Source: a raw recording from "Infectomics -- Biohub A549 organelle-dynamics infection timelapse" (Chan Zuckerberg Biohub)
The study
Live A549 human lung adenocarcinoma cells carrying a fluorescent organelle reporter are filmed over time on Mantis, a combined label-free and light-sheet microscope. The listed conditions for this marker are uninfected and dengue virus (MOI 5).

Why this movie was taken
It is one of 12 uninfected control fields (wells B1 and B4), this one from well B4, with no virus or vehicle added. It was not selected for any event. Top panel: green = TOMM20 (mitochondria), magenta = mCherry viral infection sensor. From general knowledge, not the record, such sensors are anchored in the endoplasmic reticulum and enter the nucleus once cut by the viral protease. Bottom panel: label-free phase of the same field, one plane. 0.189 µm per pixel; 50 frames, 28 min apart, from 4.5 h to 27.37 h after the plate's other wells were infected (taking the archive's clock as the first frame). Fluorescence is a projection that may not span the whole cell depth, with gamma 0.7; the brightest parts can saturate. Bleaching, drift and focus are uncorrected. Fields of one well may overlap.

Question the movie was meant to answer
Without virus, how do the cells, their mitochondria and the sensor signal look and behave over about 23 h, as a baseline for the infected wells?

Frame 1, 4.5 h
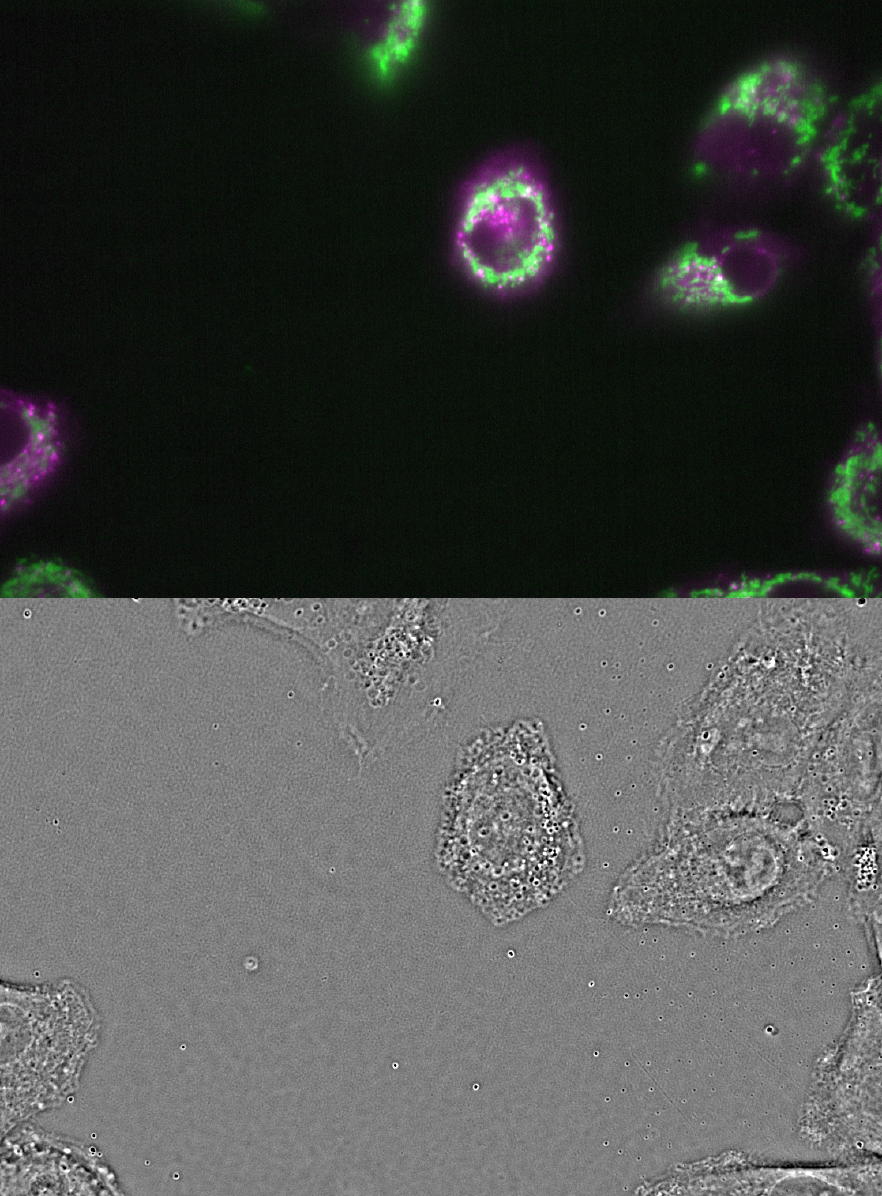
These are A549 cells, a lung adenocarcinoma line with alveolar type II-like traits, growing sparsely with open substrate between them. TOMM20, a receptor of the outer-membrane import complex, marks their mitochondria, which normally move on microtubules, fuse and divide. The mCherry sensor should stay on the ER and nuclear envelope until a viral protease releases it into the nucleus. With no virus here, the movie tests how much mitochondrial shape, sensor location and cell health vary on their own.

The cells are in interphase, attached and spread, with intact nuclei in phase. Their mitochondria are short rods and grains gathered near the nucleus: the isolated cell rings its nucleus with them, while its neighbour to the right packs most to one side, perhaps reflecting polarity. That neighbour's sensor outlines a dim nucleus, as expected for uncleaved, envelope-bound protein. The isolated cell also carries bright sensor puncta, possibly mCherry surviving in lysosomes, and many phase-dense granules that could be lipid droplets or lamellar body-like vesicles.

In the cell above that neighbour, diffuse sensor signal appears to overlie the nucleus. Without virus, this may be out-of-focus ER or uncleaved background, so nuclear-area signal alone cannot establish infection. Expression also differs from cell to cell.

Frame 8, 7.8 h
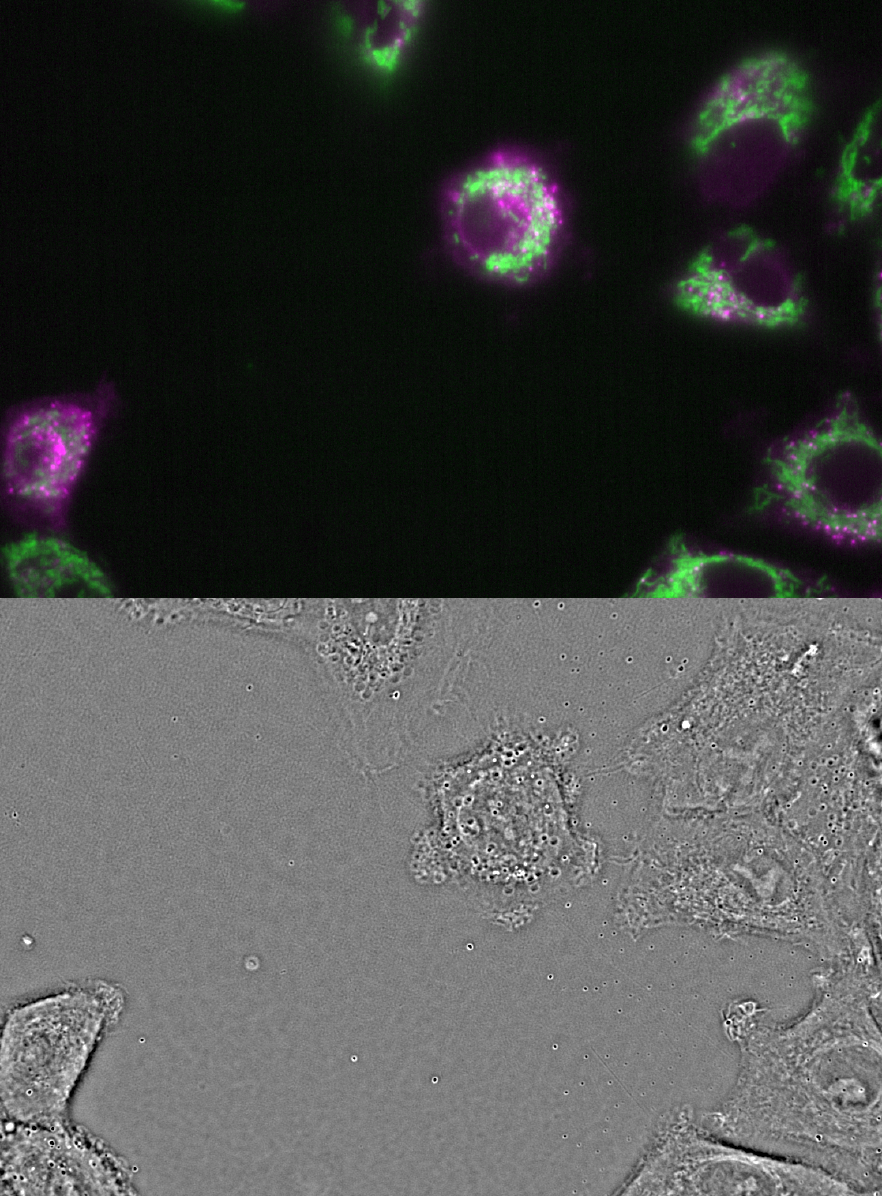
The cells are exploring the substrate and repolarising, and their organelles rearrange with them. The isolated cell pushes out ruffled lobes in one direction after another and withdraws them, so its body barely travels. This is probably Rac/Arp2/3-driven protrusion with no lasting front. Inside, its mitochondrial ring has become a crescent, with the nucleus displaced to the opposite side and the sensor puncta on the crescent side, near the nucleus. Microtubule motors repositioning organelles around a shifted centrosome could do this.

The lower-right cell does advance, spreading into open space behind a ruffling lobe. Thin mitochondrial filaments reach into its new extension, while most stay perinuclear. The lower-left cell blebs along its free margin from 5.0 to 7.3 h, probably from cortical contraction. In the last interval it loses the blebs and draws in to a smooth, thicker, angular body with one ruffling corner and mitochondria over its nucleus; this may be retraction and repolarisation or early rounding.

In the upper-right cell, diffuse sensor signal has filled the nuclear oval throughout without rising. By 7.8 h it falls off sharply at the nuclear edge, to a fraction of its level in the adjoining cytoplasm. That makes out-of-focus ER less likely and supports a virus-independent nuclear background.

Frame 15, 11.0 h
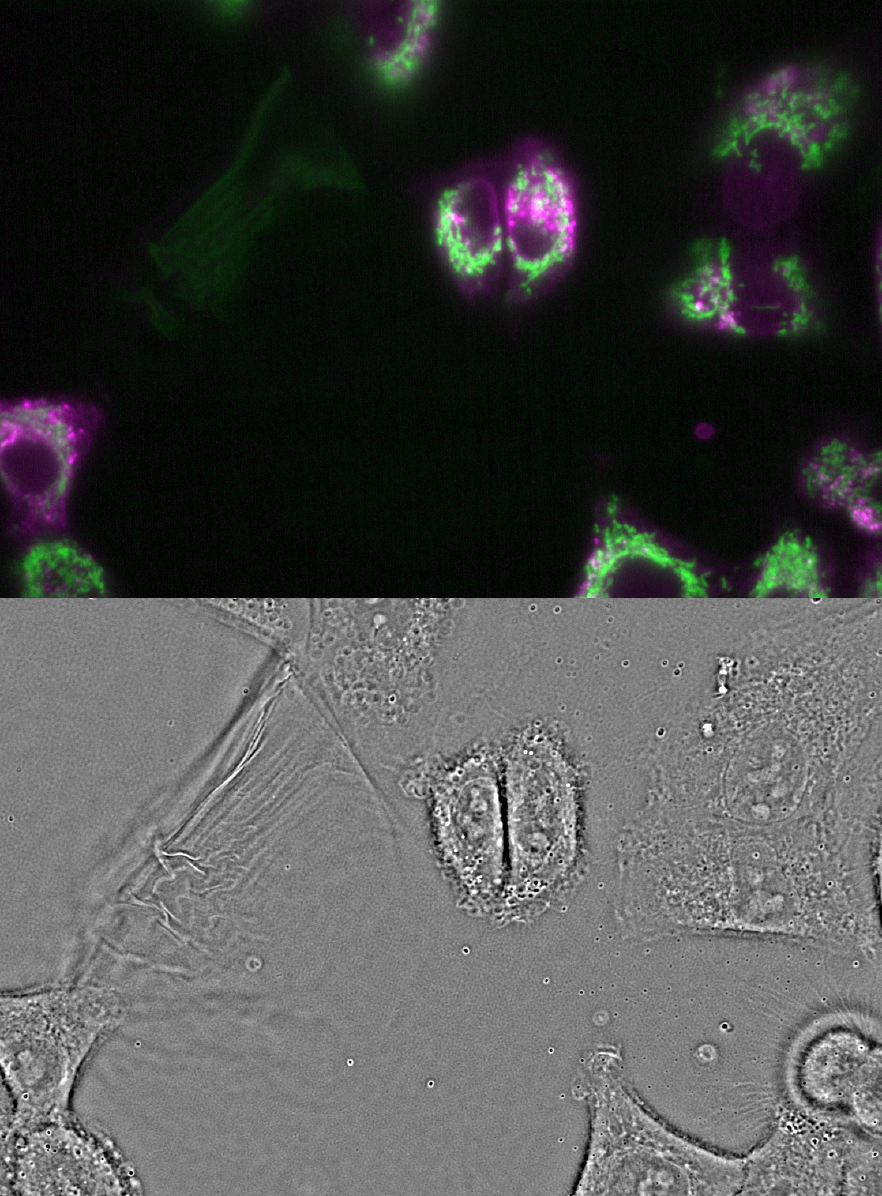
The isolated cell divides in under an hour. It is still one interphase cell at 9.2 h; at 9.6 h it is a rounded mitotic cell, with its mitochondria broken into separate grains around a dark central bar, probably a metaphase plate that excludes ER and mitochondria. By 10.1 h two daughters lie side by side, and both now show nuclei with nucleoli. Both inherit mitochondria, but the right one carries most of the bright sensor puncta, which were already massed on that side of the plate at 9.6 h, so the unequal share probably follows from where the vesicles lay. The sensor again outlines the left daughter's nucleus, consistent with ER rebuilding the envelope around chromatin.

The lower-right cell, broadly spread until 10.6 h, has suddenly rounded, with retraction fibres marking its old footprint and a cleft body. Mitosis, perhaps with early furrowing, is likely, but death cannot yet be excluded.

The lower-left cell's contraction was transient: it blebs again at 9.2 h, then respreads undivided, so it was not mitotic rounding. Diffuse nuclear sensor persists in the upper-right cell. The new fibrous sheet lacks mitochondria and is probably drifting, autofluorescent material, not a protrusion.

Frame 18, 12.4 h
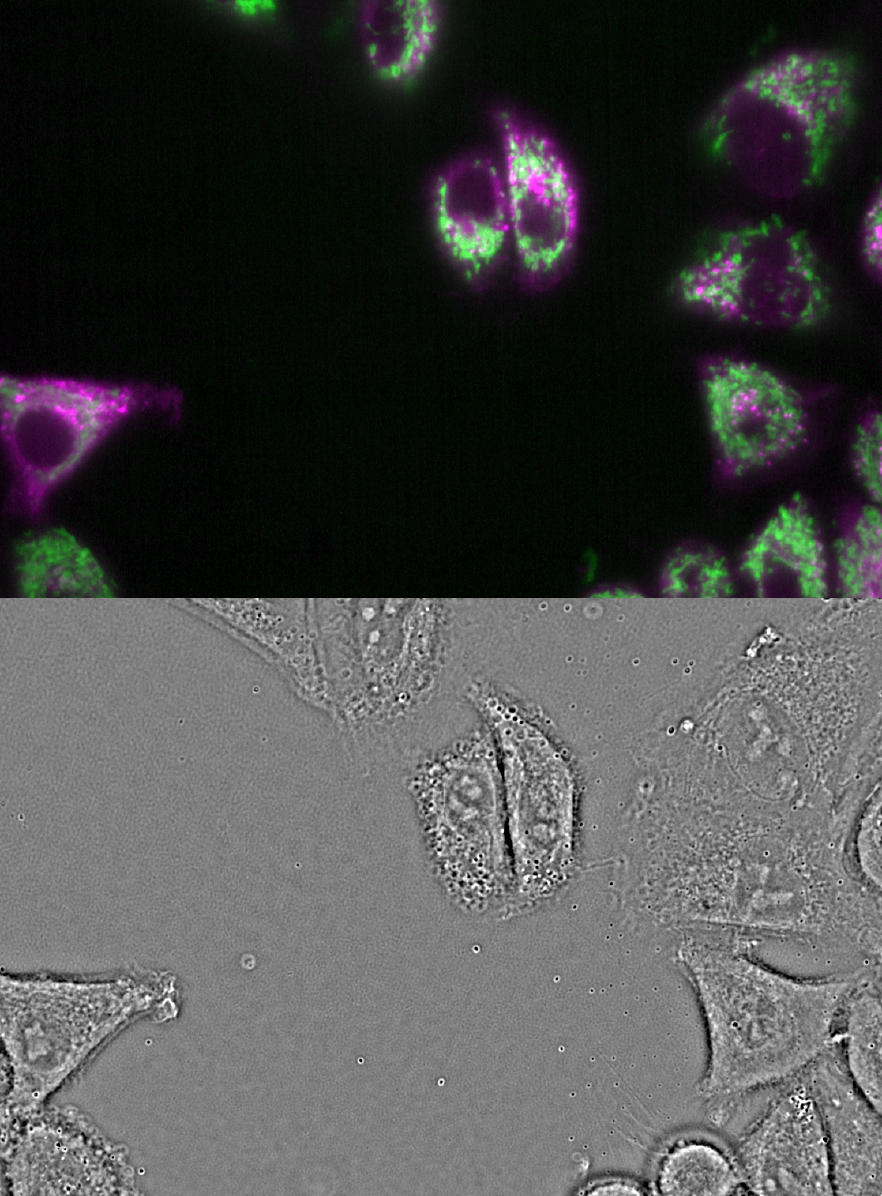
The lower-right cell's rounding was mitosis: by 11.5 h a daughter had flattened beside the old cleft site and rebuilt an angular, adherent outline with a nucleus, while its probable sister remained thicker at the field edge. Its nucleus first appears dark in the sensor channel, so passage through mitosis left no obvious nuclear accumulation here. Mitochondria then spread around and over that nucleus.

A second cell, farther left, follows. Elongated mitochondria fill its protrusion at 11.5 h; at 12.0 h it is round, with retraction fibres and scattered mitochondrial grains, consistent with mitotic Drp1-driven fission, though rounding also foreshortens filaments. By 12.4 h two round bodies adjoin, probably daughters after cytokinesis.

The first pair stays abutted while its right daughter elongates and its left daughter gathers mitochondria at one pole. The lower-left cell advances a ruffled, sensor-bearing, mitochondria-poor tip. Diffuse nuclear sensor persists in the upper-right cell. The sheet vanished by 11.5 h, supporting drifting debris.

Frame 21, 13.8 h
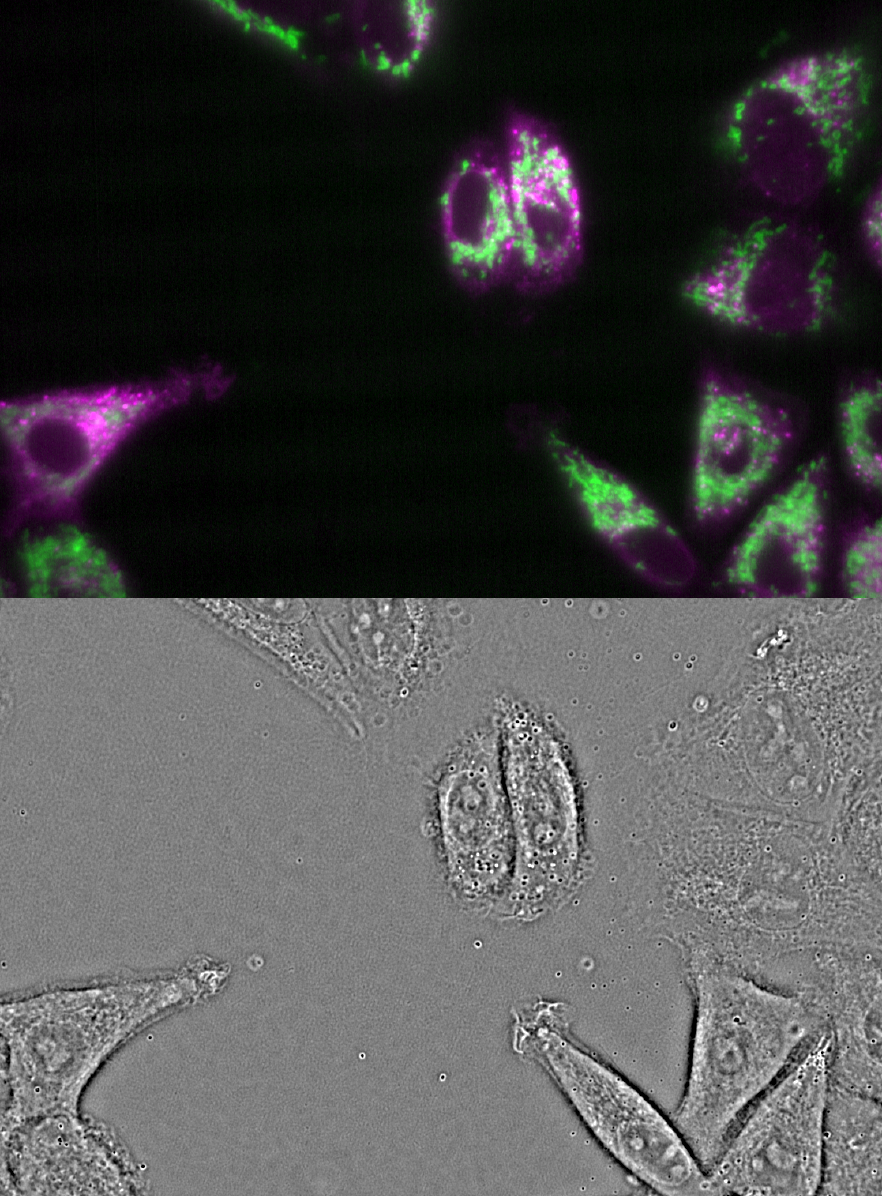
A daughter from the second division leaves mitosis and polarises quickly. One of the two round bodies at 12.4 h has apparently become, by 12.9 h, a flattened, ruffling cell; its sister is no longer identifiable and may lie outside the field. By 13.8 h it is a spindle with a broad actin-like ruffle in front, its nucleus behind, and mitochondria packed between them, with filaments reaching toward the front. Renewed adhesion and microtubule transport probably drive this. The sensor rims its dim nucleus, so this division also leaves no obvious nuclear accumulation.

The earlier angular daughter's mitochondria move off its nucleus into a ring, while sensor puncta stay over or beside the nucleus. The first pair remains joined; its left daughter's mitochondria spread from one pole along the shared border. The lower-left cell pauses, then extends its tip about 10 µm.

Diffuse nuclear sensor persists in the upper-right cell and is also evident in the flat cell below as mitochondria clear its nucleus, reinforcing a virus-independent background.

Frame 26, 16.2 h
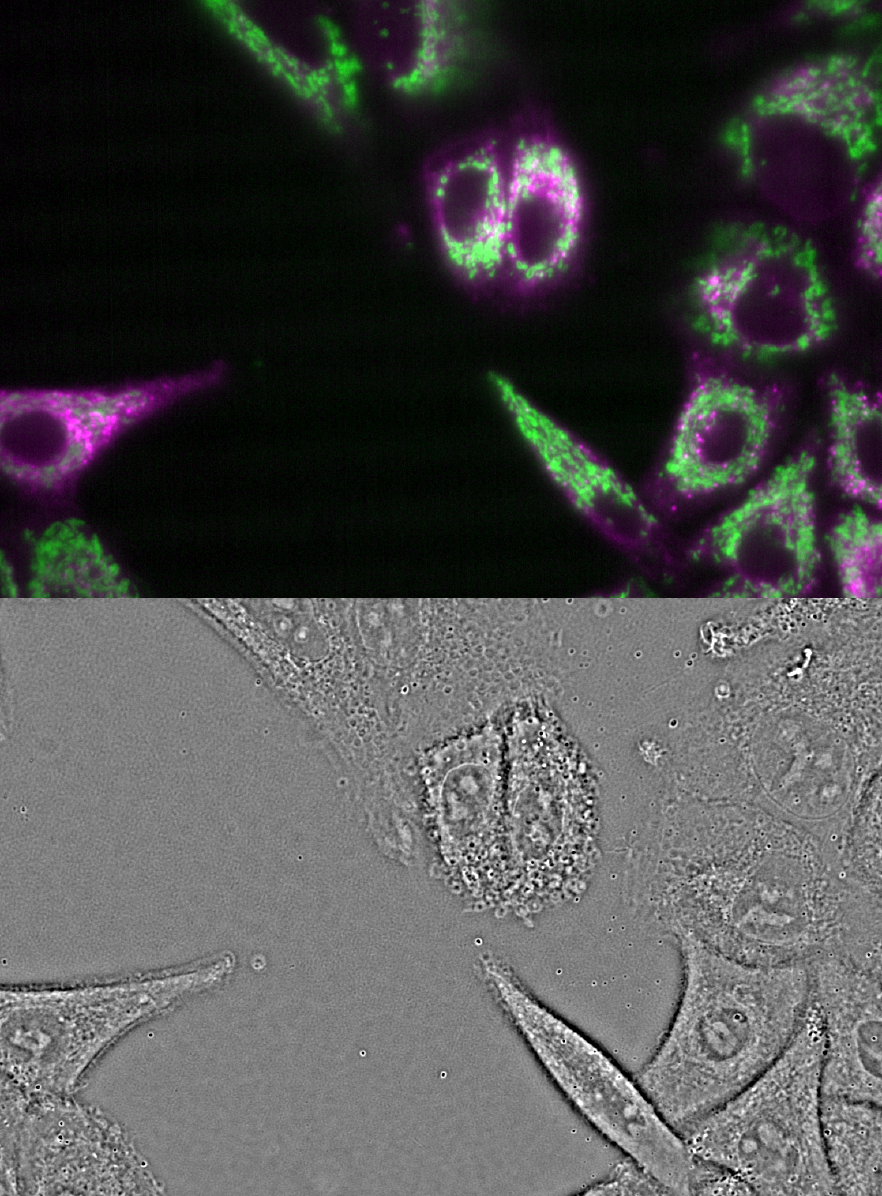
The spindle daughter trades its broad ruffle for a narrow, tapered front, but it keeps advancing in steps. The ruffle shrinks to small folds at 14.3–15.2 h, a fresh ruffling lobe carries the tip about 10 µm forward by 15.7 h, and the front then tapers by 16.2 h; the nucleus follows by a similar distance over the whole interval. This suggests that protrusion comes in bursts, with the body catching up. Mitochondria, earlier held behind the ruffle, now align along the cell axis almost to the tip, and some reach back alongside the nucleus, probably on parallel microtubules.

The cells above the first pair spread a thin lamella until it meets the left daughter. Their mitochondria follow but lag behind its edge, as expected when actin leads. The pair stays joined; its right daughter first concentrates mitochondria and sensor puncta in a cap, then extends mitochondria around a clearly sensor-poor nucleus.

The lower-left cell's tip stalls and loses its ruffles while its nucleus retreats a few micrometres, leaving a thin, apparently anchored process.

The flat right-hand cell's mitochondria become a fuller ring. Diffuse nuclear sensor persists there and in the cell above, without an obvious rise, so this background is stable.

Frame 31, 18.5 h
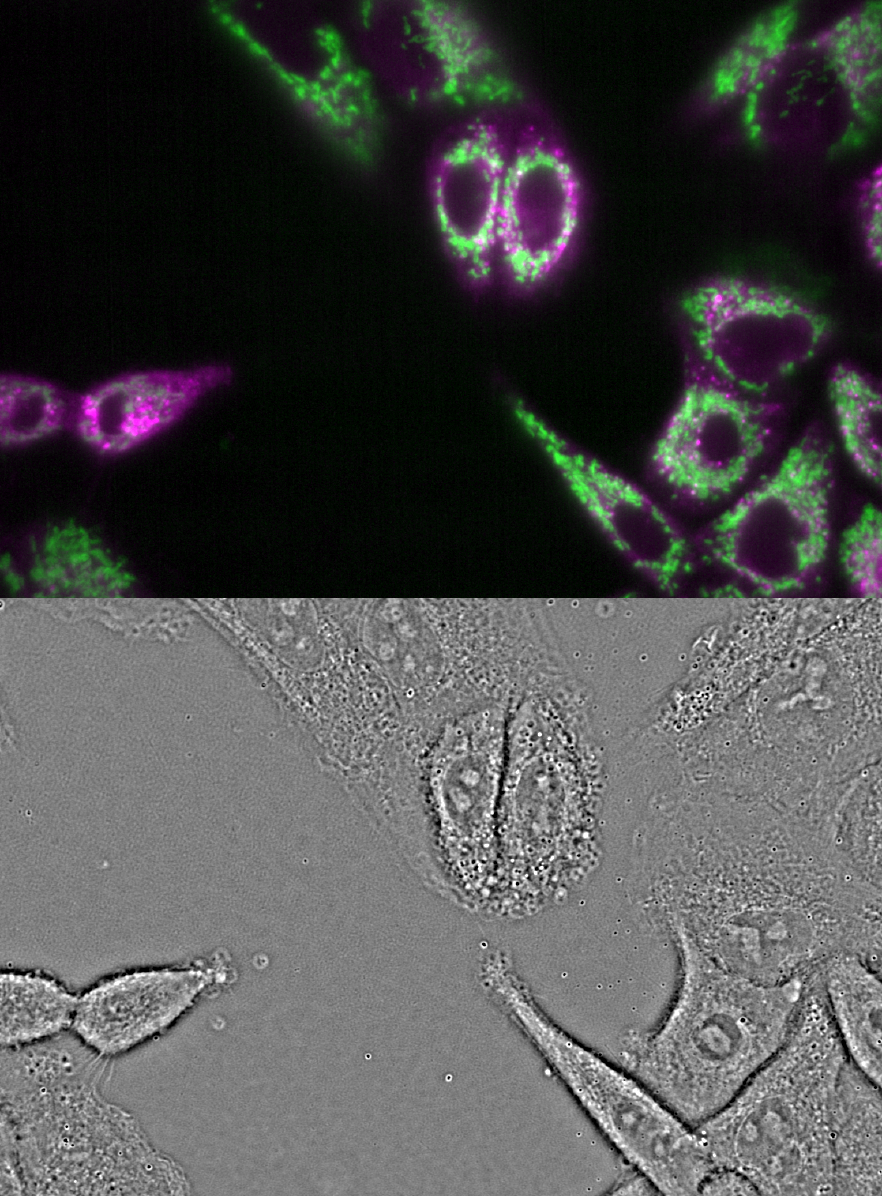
The lower-left cell divides in under an hour. Still stretched along its anchored process at 17.6 h, it is round at 18.0 h, with retraction fibres and a dark central bar in the sensor signal, probably a metaphase plate excluding ER. By 18.5 h two daughters share a narrow neck, probably the intercellular bridge. The visible daughter's tip is already back near the old one, perhaps guided by adhesive retraction fibres, along which daughters of other cultured cells respread into the mother's footprint (PMC7614879). Both nuclei are sensor-poor.

A granule-rich cell at upper right extends a long process, its mitochondria lagging behind the tip. It reaches the first pair at 18.0 h, then withdraws, as in contact inhibition of locomotion.

The spindle daughter's tip stalls; its process thins and mitochondria surround its nucleus. In the flat right-hand cell, the nucleus shifts toward the neighbour below, leaving most mitochondria and puncta behind. Its diffuse nuclear sensor persists.

The first pair's right daughter gains a faint haze over its nucleus, strongest at 18.0 h, that eases by 18.5 h while its sister's nucleus does not change. This is brief, and probably cytoplasm passing over the nucleus.

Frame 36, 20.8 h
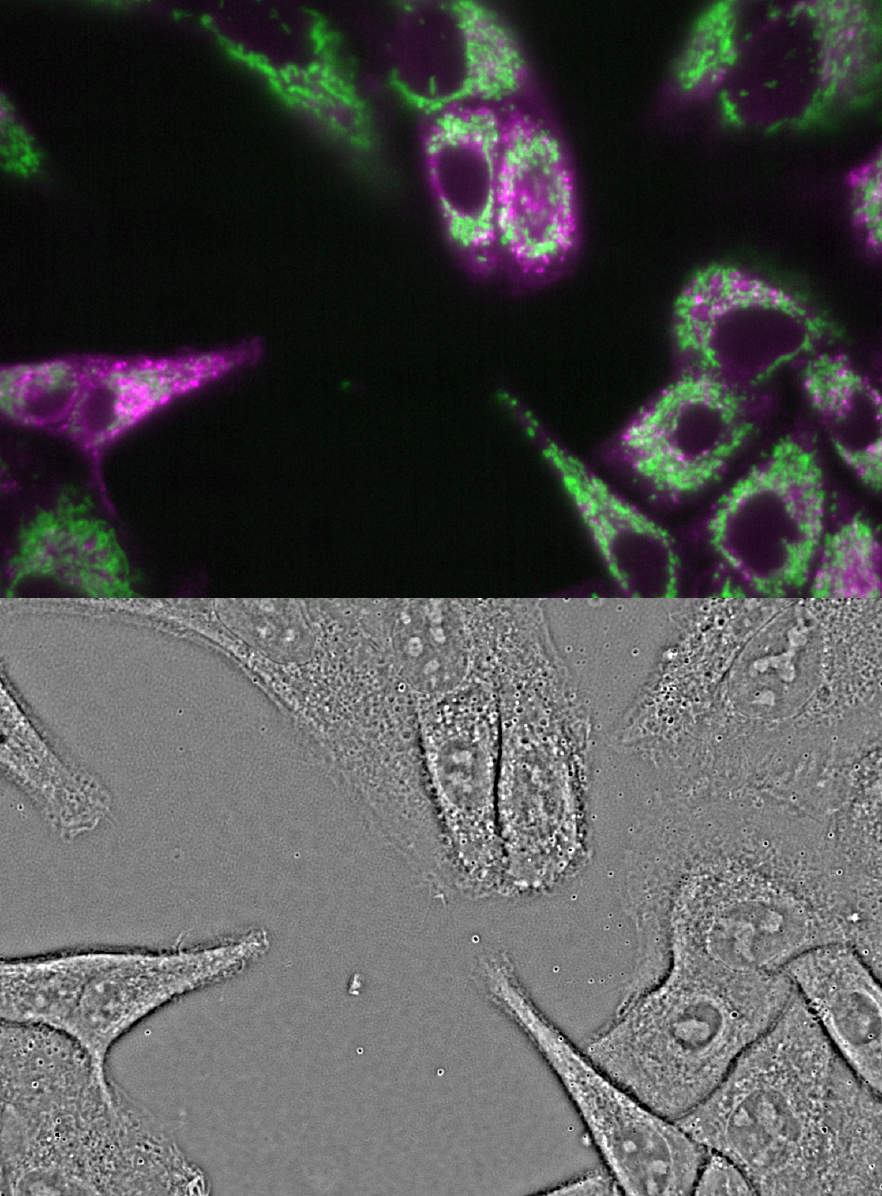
The two halves of the newly divided lower-left cell respread quickly and stay in contact. Their narrow neck is already broad by 19.0 h, with no firm boundary in phase, so a closely apposed border and a regressing furrow both remain possible. From 19.4 h, the right half draws out a second, mitochondria-poor, sensor-bearing process toward the flat cell below. It lies along earlier retraction fibres, which probably guide it.

In the first pair's right daughter, sensor signal over most of the nucleus is still low at 19.0–19.4 h, builds from 19.9 h, and is patchy and about 2.5 times higher by 20.8 h, with mitochondrial grains in the same area. This favours cytoplasm, ER and vesicles moving above or below the nucleus as the cell narrows, rather than sensor entering it; its sister's nucleus stays sensor-poor.

The spindle daughter's tip stays anchored while its nucleus retreats and its distal mitochondria thin to scattered grains. The neighbouring angular cell advances a mitochondria-poor edge to meet it. A migrating cell also enters from the left, ruffles ahead of mitochondria, then slows. Diffuse nuclear sensor in the flat right-hand cell persists without a clear rise.

